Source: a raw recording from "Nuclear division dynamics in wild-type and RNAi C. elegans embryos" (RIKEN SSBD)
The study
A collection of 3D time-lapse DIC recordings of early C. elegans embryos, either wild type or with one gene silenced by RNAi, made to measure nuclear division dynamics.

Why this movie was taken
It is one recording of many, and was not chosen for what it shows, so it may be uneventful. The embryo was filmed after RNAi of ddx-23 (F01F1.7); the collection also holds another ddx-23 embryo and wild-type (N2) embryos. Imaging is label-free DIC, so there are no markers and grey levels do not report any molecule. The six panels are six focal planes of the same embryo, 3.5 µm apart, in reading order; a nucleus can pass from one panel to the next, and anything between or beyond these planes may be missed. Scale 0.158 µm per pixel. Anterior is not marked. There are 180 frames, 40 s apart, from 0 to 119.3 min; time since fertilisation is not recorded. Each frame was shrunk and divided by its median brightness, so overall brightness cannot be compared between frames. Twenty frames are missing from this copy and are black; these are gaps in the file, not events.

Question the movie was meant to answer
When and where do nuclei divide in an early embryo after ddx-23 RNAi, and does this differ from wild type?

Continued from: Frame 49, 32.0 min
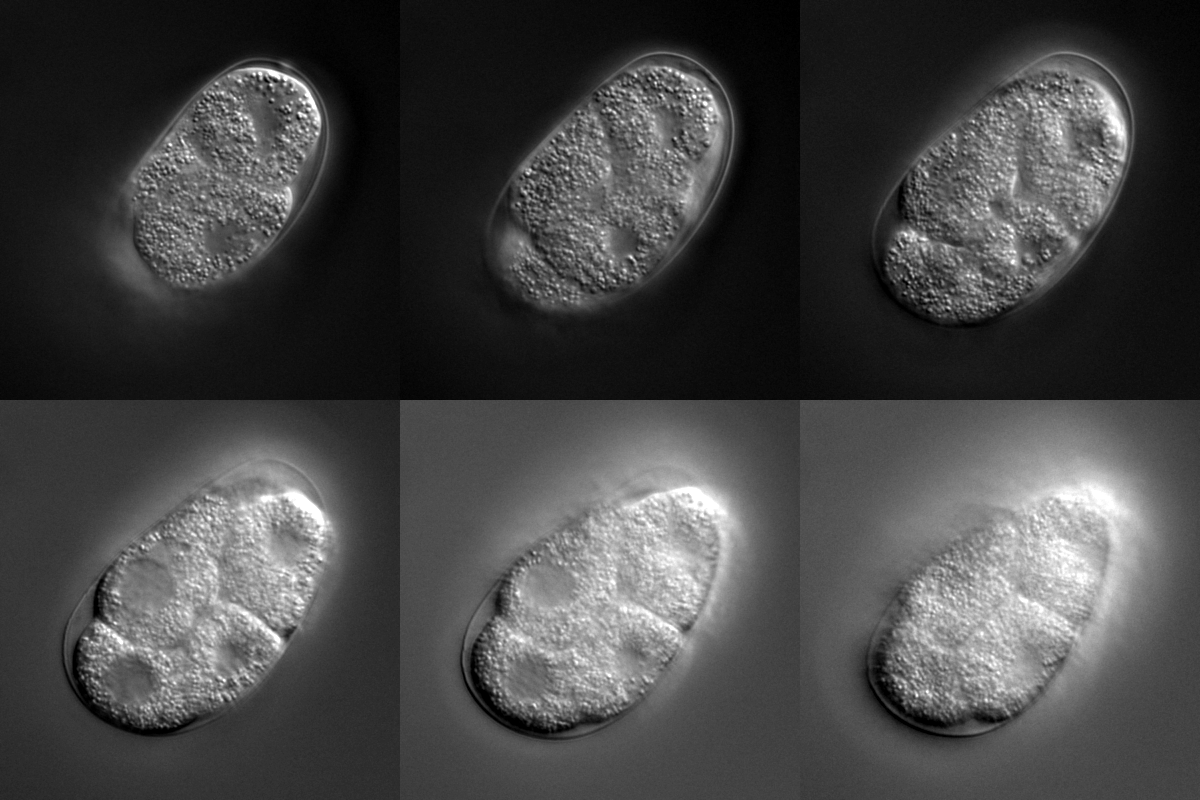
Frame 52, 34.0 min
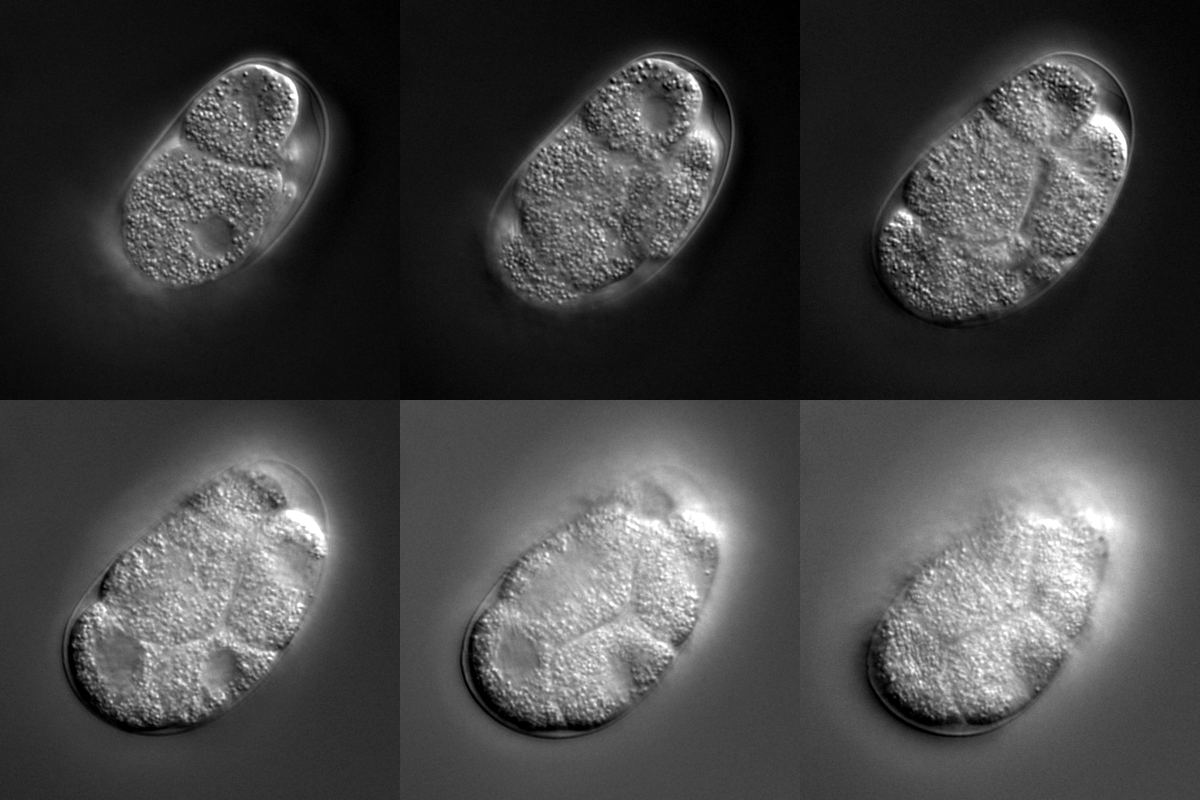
ABa and ABp complete or nearly complete division, bringing the embryo to about six cells, and EMS now enters mitosis. ABa furrows from the anterior free side: a notch is visible by 32.7 min, and by 34.0 min a cleft separates an upper daughter from a deeper one. ABp's cut probably lies nearly parallel to the focal planes, so its two daughters are known mainly from their nuclei. Rounded nuclei re-form in both upper daughters by 33.3-34.0 min, supporting the earlier reading of anaphase through the depth. The upper daughters sit slightly more anterior, resembling the wild-type left-forward skew, although this stack's handedness is not confirmed.

EMS's nucleus blurs from 32.7 min and loses its edge by 34.0 min, leaving a diffuse granule-poor area: probably envelope breakdown and spindle assembly, roughly 4 min after the AB cells. P2's nucleus stays bounded but becomes oval and shifts toward the EMS side, perhaps drawn by centrosomes in prophase. The AB, EMS, P2 order therefore persists after ddx-23 RNAi.

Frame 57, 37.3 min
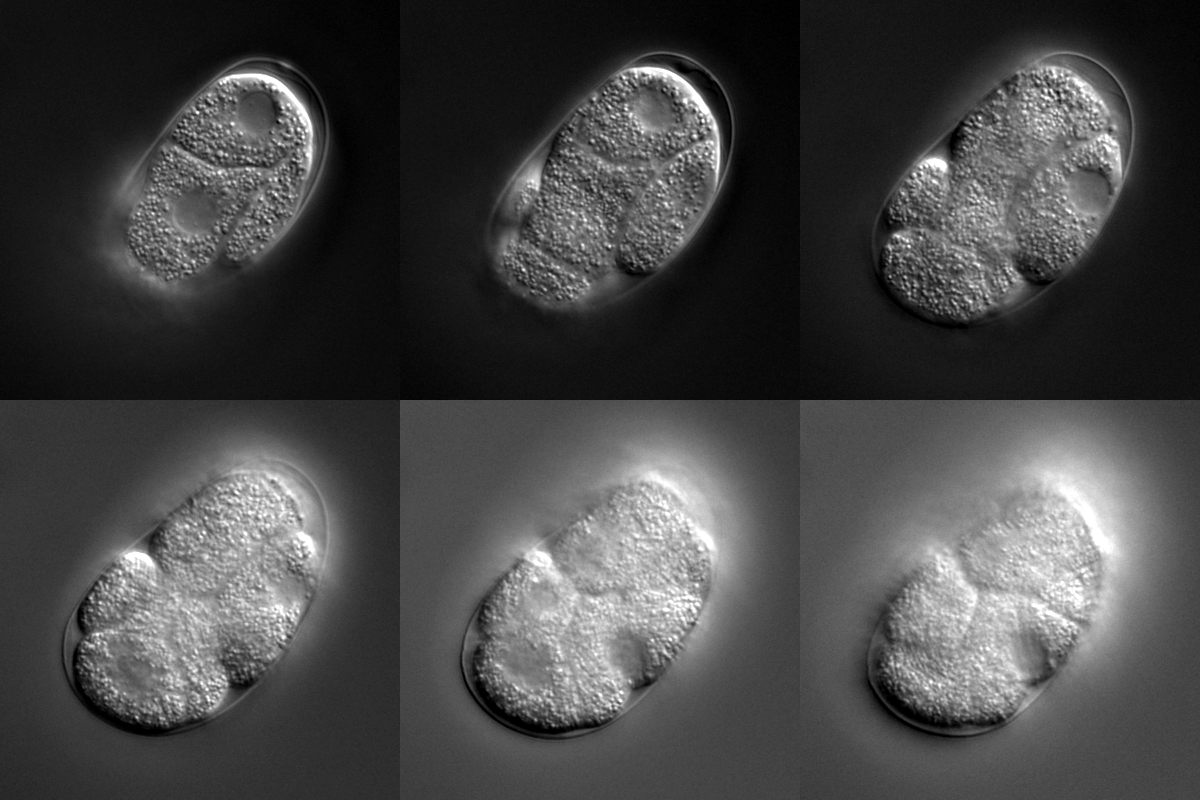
EMS divides along the long axis into an anterior MS cell and a posterior E cell, bringing the embryo to about seven cells. No furrow shows on its free side at 35.3 min. A notch appears at 36.0 min, roughly 3 min after ABa's, and by 37.3 min a boundary separates the daughters in the deepest planes, with a small, rounded nucleus re-forming in E. In wild type, Wnt and Src signals from P2 orient EMS's spindle this way; the cut fits that but does not prove the signalling. MS bulges forward beneath ABa's upper daughter, and E is the smaller in these planes.

P2 remains undivided, but its nuclear area becomes broader and less sharply edged by 37.3 min, probably as its envelope starts to break down.

The four AB granddaughters are in interphase with distinct nuclei. ABp's upper nucleus moves toward mid-cell, while ABa's deeper daughter now reaches the top plane, spreading along its neighbours. ddx-23 RNAi has not visibly changed the order or axis of these divisions.

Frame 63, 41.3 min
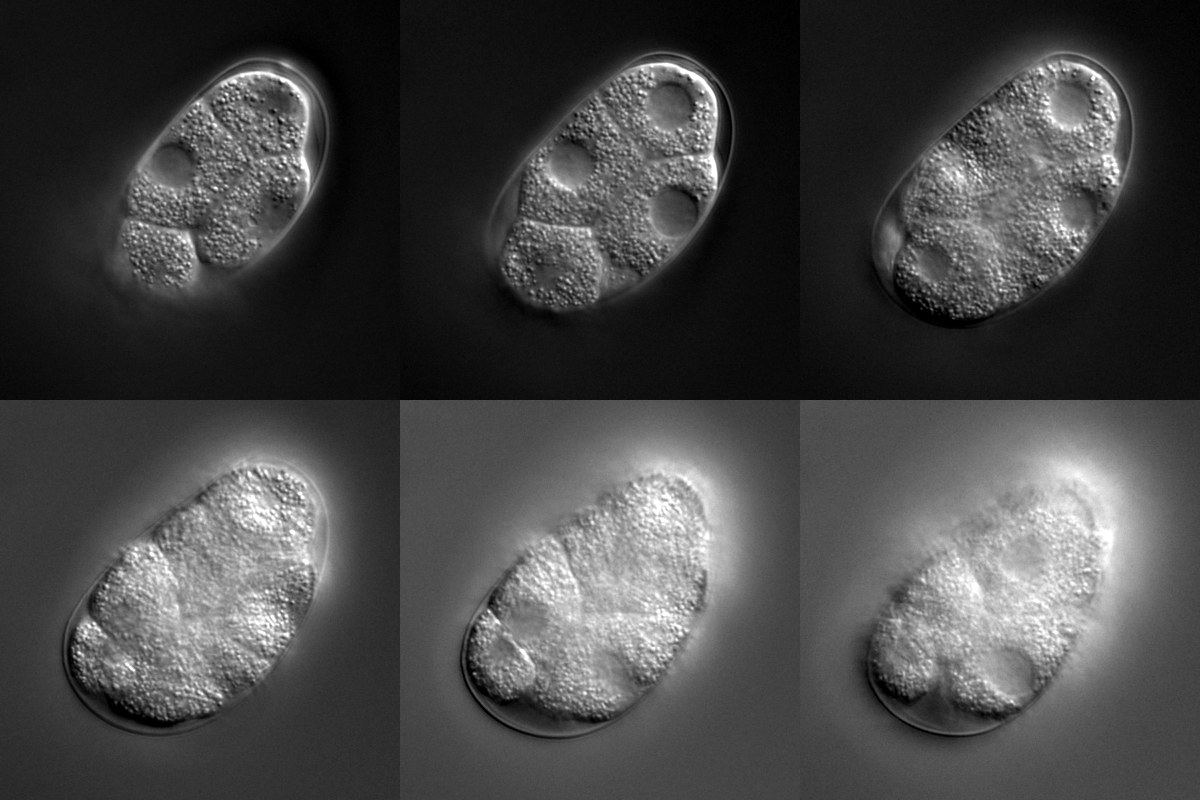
P2 completes an unequal division, bringing the embryo to about eight cells. It is uncleft at 38.0 min, but by 39.3 min a small posterior cell lies beside E in the deeper planes, while the larger daughter sits in the upper planes. These are probably P3 and C. In wild type, PAR polarity also places the smaller germline daughter, P3, next to E. C's nucleus is distinct by 41.3 min. P2's furrow follows EMS's notch by about 2-3 min, so ddx-23 RNAi still preserves the AB, EMS, P2 order.

MS and E now have clearer nuclear areas, consistent with interphase. All four AB granddaughters keep round nuclei, with no sign of mitotic entry. They also rearrange: ABa's upper nucleus drops to deeper planes while its sister's rises, opposite movements that focus drift alone cannot explain. These cells fill much of the anterior shell space, probably through changing cortical tension and adhesion, with some cell rolling.

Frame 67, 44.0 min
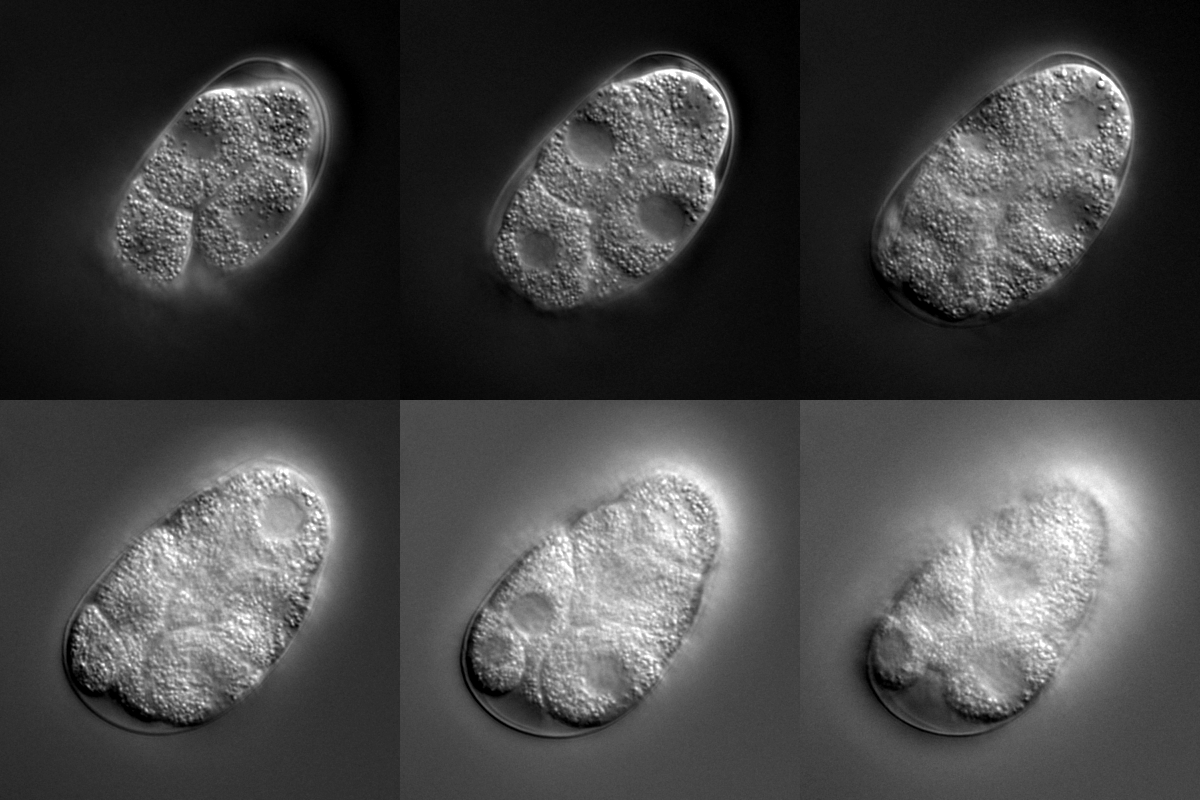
The eight cells stay undivided but keep rolling past one another. C's nucleus climbs from the third plane into the second between 42.0 and 44.0 min, and C spreads forward along ABp's upper daughter, whose own nucleus shifts anteriorly. At the anterior end, ABa's upper nucleus continues to sink, becoming clear in the fourth plane, and that cell draws back from the shell in the top plane. Since C rises while ABa's daughter sinks, focus drift alone cannot explain this. Cortical tension and changing contacts probably drive the movement, as in the chiral rearrangements of wild-type embryos, though this stack's handedness is unconfirmed.

Posteriorly, P3 rounds up with a distinct nucleus and E's nucleus becomes sharper, as expected for interphase after their recent births. ABp's deeper nucleus loses some edge in the deepest plane by 44.0 min, but it also appears one plane higher, so movement explains this as well as prophase. No furrow or clear envelope breakdown appears, so this interval gives no sign that ddx-23 RNAi has disturbed AB timing.

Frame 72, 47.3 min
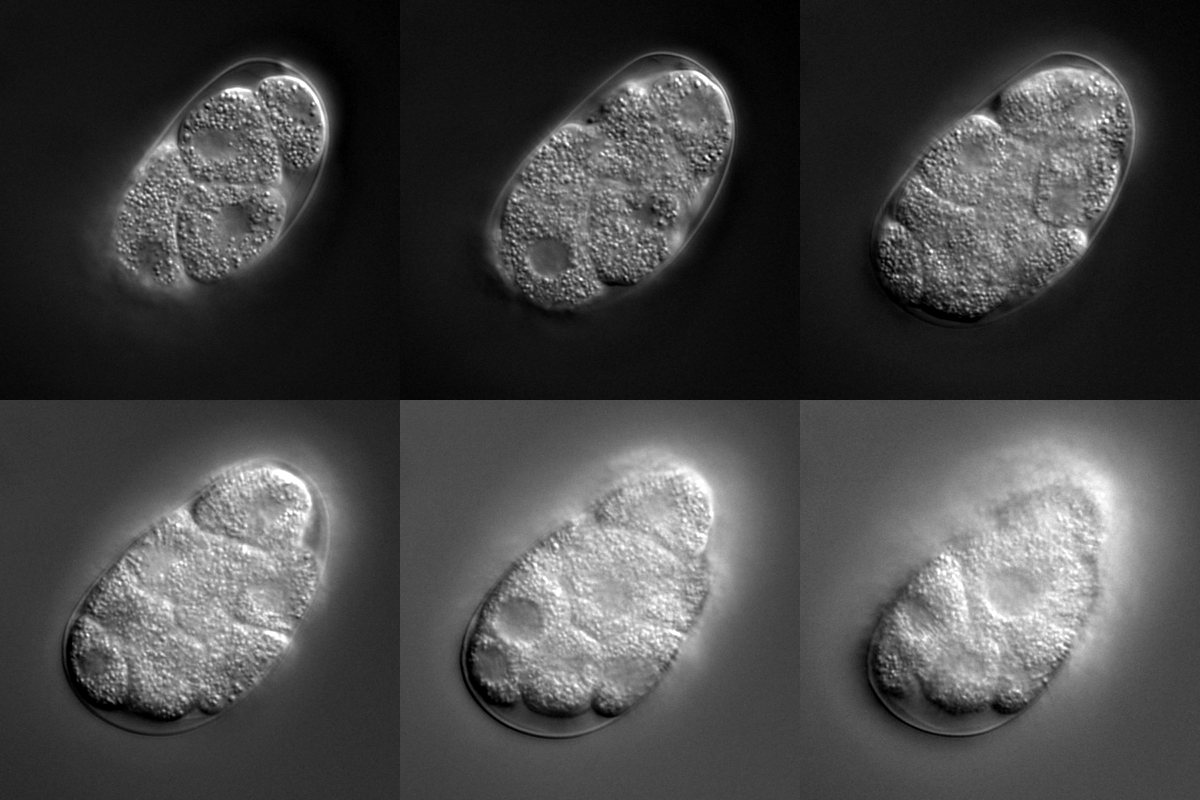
All four AB granddaughters go through mitosis nearly together, bringing the embryo to about 12 cells. Their nuclei shrink or blur between 44.7 and 45.3 min, so their envelopes are probably breaking down. By 46.0 min the cells are stretching, as expected if anaphase spindles are elongating. Clefts appear at 46.7 min in both the upper and deeper AB cells, and by 47.3 min rounded daughters with re-forming nuclei fill the upper planes. The deeper ABp daughter is notched on its free side, so its cut may not be complete. The fading edge noted in that cell at 44.0 min was therefore probably early prophase, at least in part.

MS, E, C and P3 keep bounded nuclei, and MS's becomes clearer in the deepest plane. The AB cells' lead persists, and furrowing comes about 14 min after the previous AB round, close to the interval before that. ddx-23 RNAi has not visibly slowed or desynchronised AB's cell cycle by this stage.

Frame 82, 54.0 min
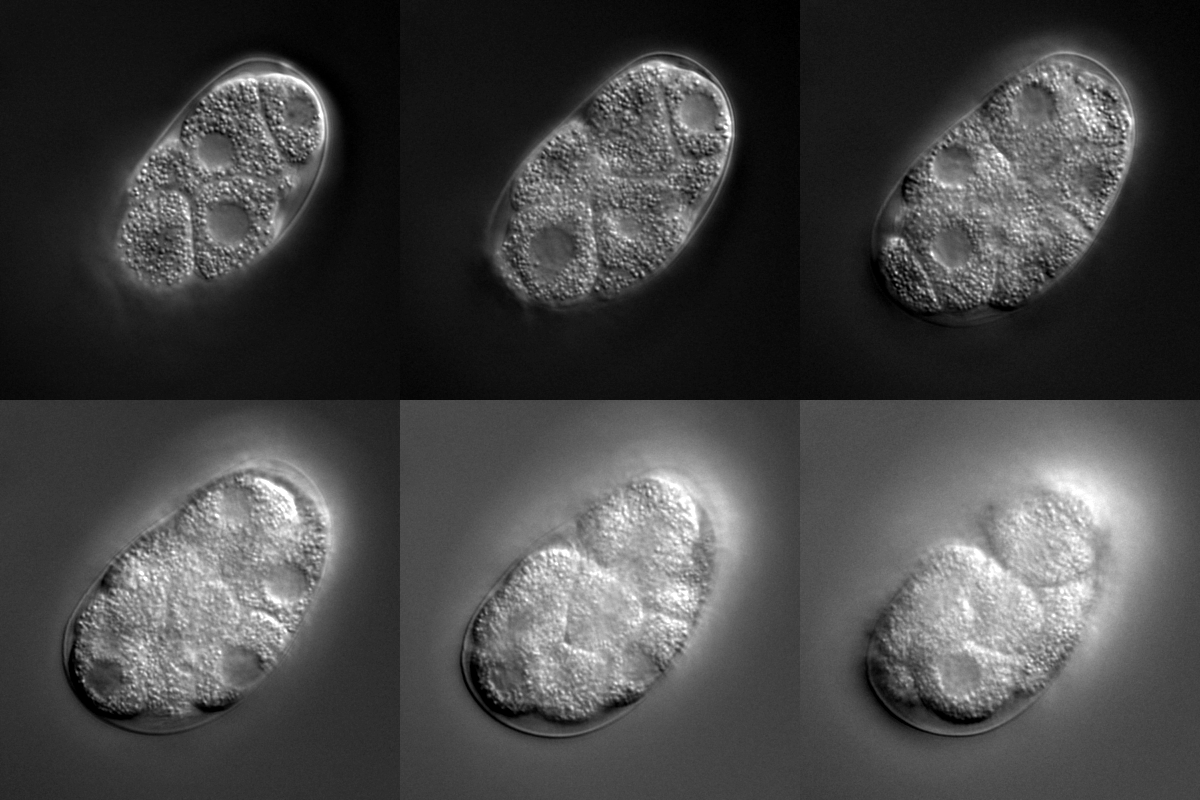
MS enters mitosis and probably divides, bringing the embryo to about 13 cells, with E following just behind. MS's nucleus is still bounded at 50.7 min, blurs by 52.0 min and is lost by 52.7 min, consistent with envelope breakdown. By 54.0 min a cleft in the deepest planes sets off a rounded anterior cell, probably MSa, from a posterior part beside E, though complete separation cannot be confirmed. E's nucleus stays sharp until 52.7 min but is faint by 54.0 min, so its envelope is probably breaking down. MS also leads E in wild type. MS furrows about 17-18 min after EMS's notch, against 14 min for the last AB cycle, so ddx-23 RNAi has not visibly erased these lineage differences.

The deeper ABp daughter finishes dividing, and the AB cells rebuild sharp nuclei in interphase while flattening against one another. C's nucleus enlarges and moves deeper but, like P3's, remains bounded.

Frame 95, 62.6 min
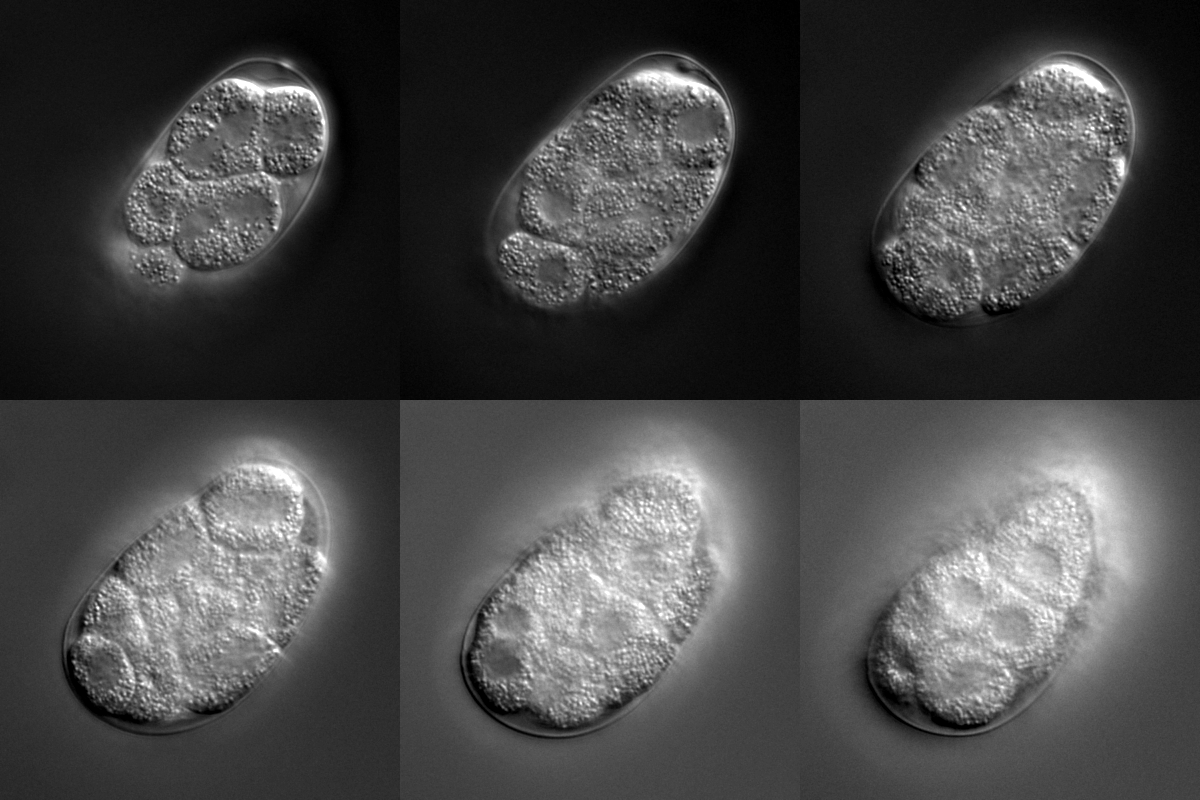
The embryo reaches about 15 cells as E and then C divide, and then the eight AB cells enter the next mitosis together. E's free side is notched at 55.3 min, and small nuclei re-form on both sides of the cut by 56.0-56.7 min. E therefore cleaves little more than a minute after MS and about 19 min after EMS's furrow. C's nucleus loses its edge from 55.3 min, becoming a diffuse granule-free area by 56.7 min, probably a spindle after envelope breakdown. By 58.7 min a cleft separates a rounded posterior daughter, Cp, from Ca, roughly 19 min after P2's cut; Cp's nucleus is distinct by 61.3 min.

In the deepest planes several small round nuclei lie close together by 62.6 min, probably MS and E daughters, although they cannot all be told apart. P3 is still undivided at the posterior pole, with a bounded nucleus.

The AB nuclei stay round and sharp until about 60.0 min, then most blur, and one disappears from the third plane by 62.6 min. That is about 16-17 min after the last AB envelope breakdown, and no furrows show yet. C before AB, with P3 last, is the wild-type order, so ddx-23 RNAi still has not visibly disturbed lineage timing.

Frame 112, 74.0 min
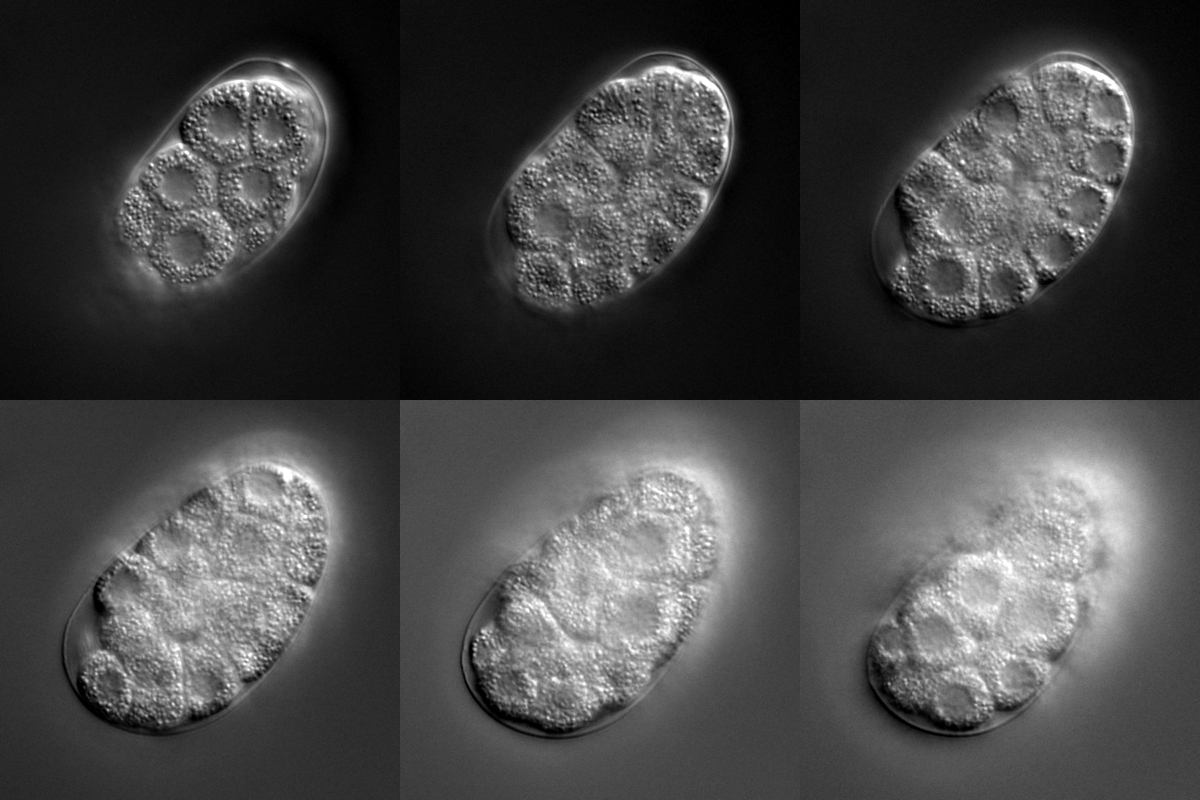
The eight AB cells complete their mitosis almost together and P3 divides just after them, making 16 AB cells and about 24 cells in all; the rest of the interval is mainly interphase. The stretched upper AB cells at 62.6 min are replaced by shorter daughters by 64.0 min, about 17 min after the previous AB furrows. Cycles also lengthen gradually in wild type (PMC4309120), so this gives no clear sign of a ddx-23 RNAi delay.

At the posterior pole P3's nucleus is still visible at 64.0 min but lost by 64.6 min. A notch appears in the deeper planes by 66.0 min, roughly 27 min after P2's cut. Two separate cells follow, probably D, whose nucleus re-forms by 70.6 min, and a smaller, deeper P4; which is which is inferred. The germline lineage is thus again the slowest to cleave.

The AB nuclei grow round and sharp by 68.0-70.0 min, and most are still bounded at 74.0 min. Many smaller cells line the embryo's flank, with nuclei near the free surface, while a granule-free patch appears between their inner ends from about 71 min, perhaps the beginning of a small blastocoel.

Several bounded nuclei persist in the deepest planes, presumably including MS and E daughters. Posterior cells also draw back from one side of the shell; cortical tension could do this, but no cell is clearly seen entering the interior, so gastrulation cannot be claimed.

